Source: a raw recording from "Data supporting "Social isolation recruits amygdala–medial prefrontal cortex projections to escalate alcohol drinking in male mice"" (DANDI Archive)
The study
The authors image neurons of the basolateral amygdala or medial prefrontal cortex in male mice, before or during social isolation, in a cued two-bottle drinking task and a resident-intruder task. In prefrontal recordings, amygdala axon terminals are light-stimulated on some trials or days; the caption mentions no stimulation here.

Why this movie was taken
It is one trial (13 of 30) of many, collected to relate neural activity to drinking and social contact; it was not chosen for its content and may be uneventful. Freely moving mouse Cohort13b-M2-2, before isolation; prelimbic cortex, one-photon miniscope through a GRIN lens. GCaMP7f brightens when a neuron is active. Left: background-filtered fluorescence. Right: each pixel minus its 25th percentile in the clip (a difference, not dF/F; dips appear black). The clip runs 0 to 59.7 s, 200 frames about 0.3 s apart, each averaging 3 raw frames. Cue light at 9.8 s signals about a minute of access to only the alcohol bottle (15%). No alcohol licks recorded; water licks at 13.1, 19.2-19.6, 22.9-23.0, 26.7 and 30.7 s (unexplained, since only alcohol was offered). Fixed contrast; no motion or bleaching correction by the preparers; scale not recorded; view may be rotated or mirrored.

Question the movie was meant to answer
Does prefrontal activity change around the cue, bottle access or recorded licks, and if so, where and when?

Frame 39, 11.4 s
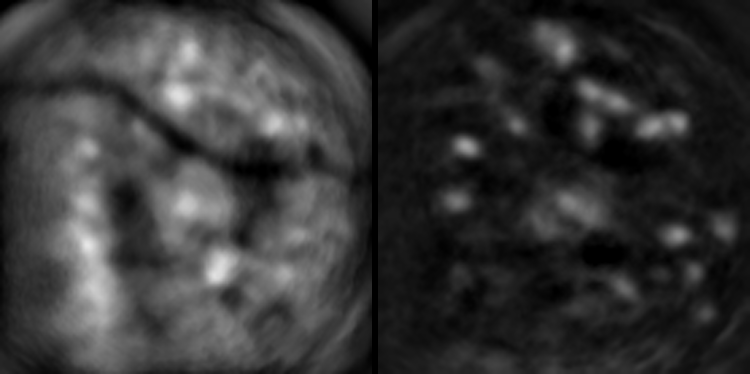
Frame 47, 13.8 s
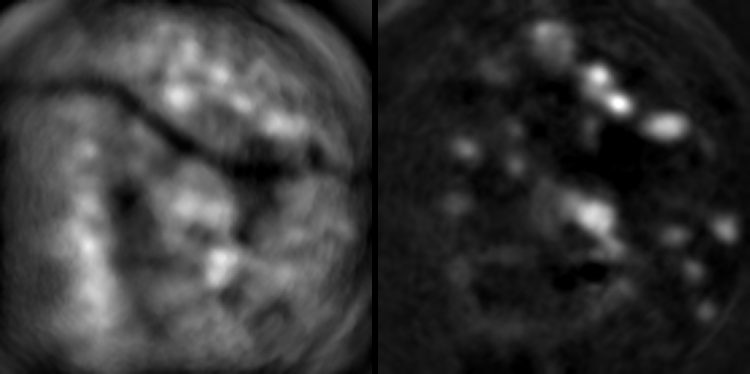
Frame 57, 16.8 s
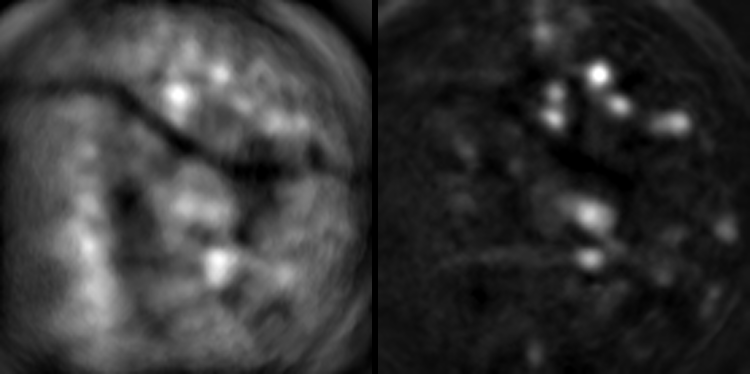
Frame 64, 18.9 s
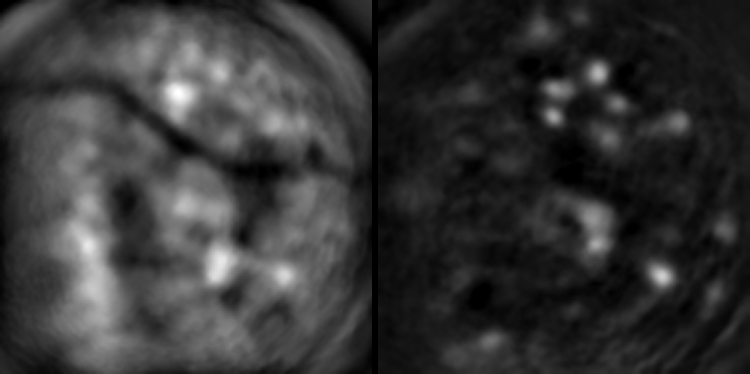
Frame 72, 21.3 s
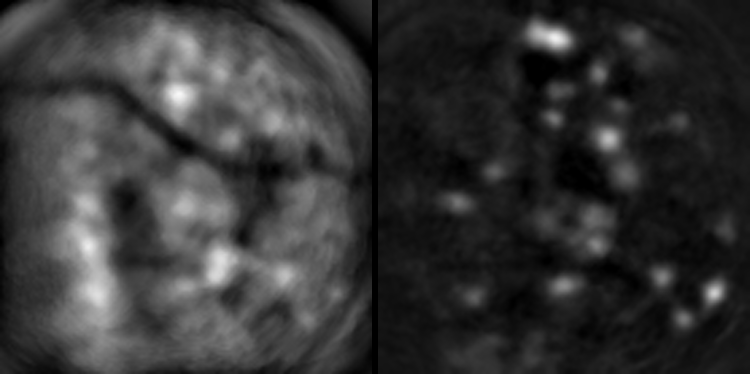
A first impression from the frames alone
One prelimbic cell rises after the cue and with both multi-lick bouts, but not at the three single licks. Seen: this cell jumps at 10.2-10.5 s (cue 9.8 s), at 19.2-19.5 s (four-lick bout) and at 23.1-23.7 s (after the three-lick bout). It shows no new rise at 13.1, 26.7 or 30.7 s. In my earlier time-shift check, no cell gave three rises this large at displaced event times. Inference: it may signal consummatory bouts or cue-triggered engagement rather than single spout contacts. Against this, it was active at 0 s, rose at 50.1 s with no logged event, and was chosen afterwards from about 60 signals.

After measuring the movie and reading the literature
One prefrontal cell fires near cue and licks
In one minute of recording, one mouse prefrontal neuron out of about 97 signals brightened just after a light cue and at two short runs of licks but not clearly at three lone licks; it also brightened once with nothing logged, the pattern was not found in five other movies, and chance is not ruled out.

The decisive test, the same cell over the other 29 trials with the mouse in view, could not be run. What follows rests on one cell in one minute.

The cell is real and the first reader's timings hold. In the bright column at the left of the field it gives four large calcium events with the same footprint, on a field that moves less than half a displayed pixel. Three fall at 10.25, 19.25 and 23.2 s, near the cue (9.8 s) and the two multi-lick runs; the fourth, equally large, is at 50.05 s with nothing logged. None of three single licks has a large rise, though two may have small ones. It is 1 of 97 signals with this pattern and ranks first at all three events.

Could this be luck? Sliding each cell's onsets in time gives some cell with the exact pattern in about 1% of shuffles with a 0.75 s window, but in 5% with 1.5 s, and with 0.45 s the detector no longer scores this cell at one run. If any three of six events may be chosen, some cell qualifies in 16%. Across the field, activity at cue and bouts is close to chance. A link to something the mouse does is my preferred reading, with chance a serious rival.

'Runs, not single contacts' is not supported. At 19.25 s the rise starts with the first lick, before a run differs from a single lick. The second run has three licks within about 0.1 s, faster than ordinary mouse licking, so it may be a sensor or paw contact; and this water spout was not on offer. The response there grows for nearly a second after the last lick. The cue-linked rise precedes the bottle, which Methods place 3 s after the cue, so bottle arrival does not explain it.

In 0 of 5 other movies does a cell join cue and all bouts. In the only one of the same mouse, the cell is not securely identified and the mapped site shows no standout rise at cue or bout.

The file's processing is unlikely to create the rises: they appear in the left panel without baseline subtraction. But averaging three raw frames limits timing to about 0.3 s, one-photon imaging can mix neighbours, the event pattern was chosen from this excerpt, and one trial of 30 cannot give a response rate.

The source reports averaged prefrontal water responses, not this contrast in the passages read. Rat work already describes prefrontal cells tied to lick bouts more often than to the first lick alone. At best this is a small new case of that kind.

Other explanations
1. Chance coincidence chosen afterwards (about 33%). For: letting any 3 of 6 events count, some cell qualifies in 16% of shuffles at 0.75 s (2.7% at 0.45 s, 35% at 1.05 s, 65% at 1.5 s), and 2 cells actually qualify at 0.75 s; if a cell hits two of five lick events, those are the two multi-lick ones 1 time in 10; in six movies hits at cue and bouts are close to chance. Against: exact pattern rare with tight windows; an amplitude-based any-3-of-6 test gives 0.3%, though it favours this cell.
2. Cue and drinking-bout neuron indifferent to single contacts (about 12%). For: published precedent. Against: 2 bouts only; onset at 19.25 s precedes later licks; the 50 s event; possible small rises at 2 of 3 single licks; three licks within 22.9-23.0 s imply roughly 10-40 Hz after rounding, faster than ordinary mouse licking (established knowledge), so perhaps a sensor bounce or paw contact; water was not on offer.
3. Image motion, neighbour or background (about 4%). Against: sub-pixel shifts, constant footprint, surround subtracted, sharp rise and several-second decay. For: motion at 50.05 s is at the 90th percentile.
4. Single licks missed because the cell was still bright (about 3%). Against: it rose by 19 at 22.9 s from a similarly raised level; most plausible at 26.7 s, where the cell was still well above baseline.

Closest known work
Nearest, opened: PMC3622888, rat medial prefrontal spikes, mostly prelimbic. Same: under 10% of neurons were modulated by the first lick alone, about 30% by lick bouts; many reward-modulated cells were also bout-modulated. Differs: many bouts with statistics; its first lick is the first after a choice, not an isolated lick; a cue response of the same cells is not the focus. Left as new, if it held: the same cell joining an availability cue before the bottle with lick runs at a spout not on offer. One trial does not establish that.
PMC8277349 (opened in part): mouse dorsomedial prefrontal ensembles for reward cue, reward and behavioural responses; head-fixed, tone and sucrose; no bout versus single-lick test in the passages read.
PMC13633117 (opened): the source; bout-averaged prefrontal responses.
PMC10328514 (opening only): cue and lick coding across mouse cortex. PMC4375994 (opening only): prelimbic need for persistent licking.

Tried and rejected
Image motion: rejected. Background or neighbour: rejected by surround subtraction and constant footprint. Field-wide response: not found; 7, 5 and 2 cells hit cue and runs against 3.6, 3.7 and 3.5 expected. A nearby bright cell in the same-mouse movie, which rises at about 11 s, as the same cell: rejected, because it lies about 14 px right and 17 px up while neighbouring landmarks match within about 8 px; had it been accepted, a rise about 1.5 s after the cue would count as partial support. Amplitude shuffles: set aside as too generous. The timing fit crashed once on the fourth event and was rerun. Window-width check added: weakened the chance argument.

